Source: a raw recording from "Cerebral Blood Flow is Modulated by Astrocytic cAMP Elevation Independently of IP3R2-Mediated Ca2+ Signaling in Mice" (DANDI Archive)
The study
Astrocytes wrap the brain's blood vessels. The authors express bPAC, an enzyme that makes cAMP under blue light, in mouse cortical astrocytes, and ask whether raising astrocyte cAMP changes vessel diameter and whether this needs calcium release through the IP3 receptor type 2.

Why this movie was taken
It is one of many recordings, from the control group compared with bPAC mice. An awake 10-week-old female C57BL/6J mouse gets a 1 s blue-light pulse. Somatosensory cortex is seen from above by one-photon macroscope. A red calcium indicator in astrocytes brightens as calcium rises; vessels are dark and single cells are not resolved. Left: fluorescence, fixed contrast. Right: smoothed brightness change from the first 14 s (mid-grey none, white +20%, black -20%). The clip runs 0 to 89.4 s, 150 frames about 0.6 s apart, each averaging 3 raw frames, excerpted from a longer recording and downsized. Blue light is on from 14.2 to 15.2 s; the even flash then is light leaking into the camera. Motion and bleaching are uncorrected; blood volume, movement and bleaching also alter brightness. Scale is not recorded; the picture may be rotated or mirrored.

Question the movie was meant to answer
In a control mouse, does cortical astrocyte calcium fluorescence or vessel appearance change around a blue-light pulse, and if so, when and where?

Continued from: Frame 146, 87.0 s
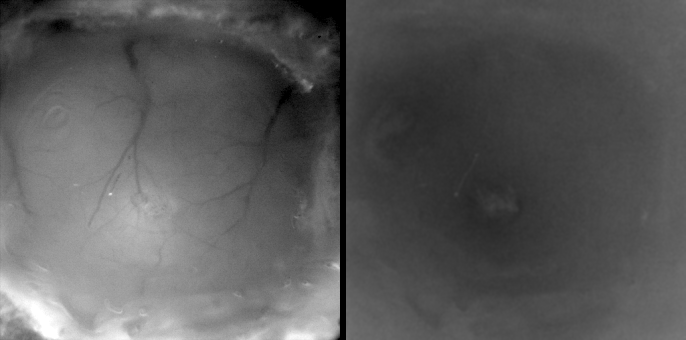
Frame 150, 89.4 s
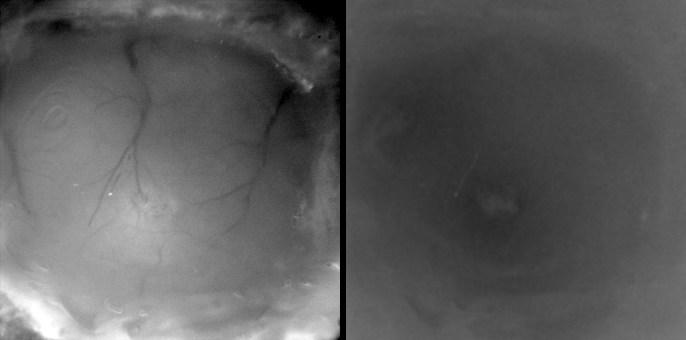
Astrocytes across the field stay in the low-signal state to the end of the clip, 74 s after the pulse ended, with calcium low or blood volume raised. The cortex remains roughly 10 to 11% below its baseline mean, about 13% beside the oval feature and 9% on the far side, and is only about half a percent brighter by 89.4 s. That is close to frame-to-frame flicker, and no clear displacement of the vessels or oval feature accompanies it; the clip ends too soon to tell whether another rise is starting.

The central patch and short line persist, and the surface vessels hold their resting width. Overall, this control cortex shows no calcium or vessel change clearly tied to the light. Its three large fluctuations, one peaking before the pulse and two beginning more than 20 s after it, each came with a temporary narrowing of surface vessels, of about 10, 4 and 5%. Brightness and narrowing together fit recurring spontaneous activity, probably arousal-linked, in which astrocyte calcium, vessel tone and brain movement change together and this single signal cannot separate them.

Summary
Cortical astrocytes tile the tissue and wrap its vessels. In other work, arousal and noradrenaline raise calcium across them (PMC10089924), largely through IP3 receptor type 2 (PMC12293227). The red indicator reports this as pooled brightness, which blood volume and movement also alter.

This cortex began about 7% below its baseline mean, rose abruptly at about 6 s and peaked near 9 s at about 9% above. It was already falling when blue light arrived at 14.2 s. After the leakage flash it stood about 3% above the mean, crossed below just after 18 s and settled near 10% below by 31.8 s. Two further field-wide rises followed, from about 36 s (peak near 40 s) and 55 to 56 s (peak near 60 s). Each fell within seconds toward a plateau, and the cortex ended about 10 to 11% below the mean, 13% beside the oval feature.

All three rises lacked a clear spreading front, suiting a shared drive, probably arousal. Surface vessels kept their layout but measured about 10, 4 and 5% narrower during the three rises, then regained their width.

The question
The movie answers this partly. Fluorescence and vessel width both changed, but neither change is clearly tied to the light. The largest rise and strongest narrowing preceded the pulse; 14.4 s shows leakage, and 15.6 s shows brightness within half a percent of its pre-pulse level. From about 18 s the tissue darkened and vessels finished widening, yet both recoveries began before the light and similar ones followed the later rises without it. The rises beginning about 21 and 40 s after light-off resemble spontaneous events. Pale lines along central vessels mark brief sideways shifts of the brain, before and after the pulse. Another awake recording of this mouse shows the same kind of rises and narrowing; one under anaesthesia has steady vessels and no rises, only a slow dimming after its shorter pulse. A control male brightened by about 10% within 4 s of the pulse, so controls can vary. One trial on a moving baseline cannot exclude a small or delayed light effect.

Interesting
1. Field-wide rises peaked about 31 and 20 s apart. They could reflect recurring arousal engaging astrocytes. I am confident of the brightness events, moderately of calcium's part. Record pupil, running and noradrenaline, and repeat with noradrenergic blockade and an inert red fluorophore.

2. Vessel width mirrored tissue brightness throughout. In the first and third rises the wide trunk narrowed and lost total darkness, which sharper focus alone would not give; in the second only finer vessels clearly narrowed. Noradrenaline could constrict vessels while raising astrocyte calcium, and less blood would itself brighten the tissue. Confidence is high in the measured narrowing, moderate in true constriction, because the change is under one pixel. Two-photon diameter measurement of arteries and veins, with reflectance at haemoglobin-absorbing wavelengths and motion correction, would test it.

3. Cortex beside the oval feature rose most in every event, while tissue around the central patch stayed bright longest after the first but lagged in the third. Local astrocyte recruitment or blood supply could vary between events. Confidence is low, because steady scattered light and focus shifts affect both places. Two-photon imaging of astrocytes there, over many events, would test it.

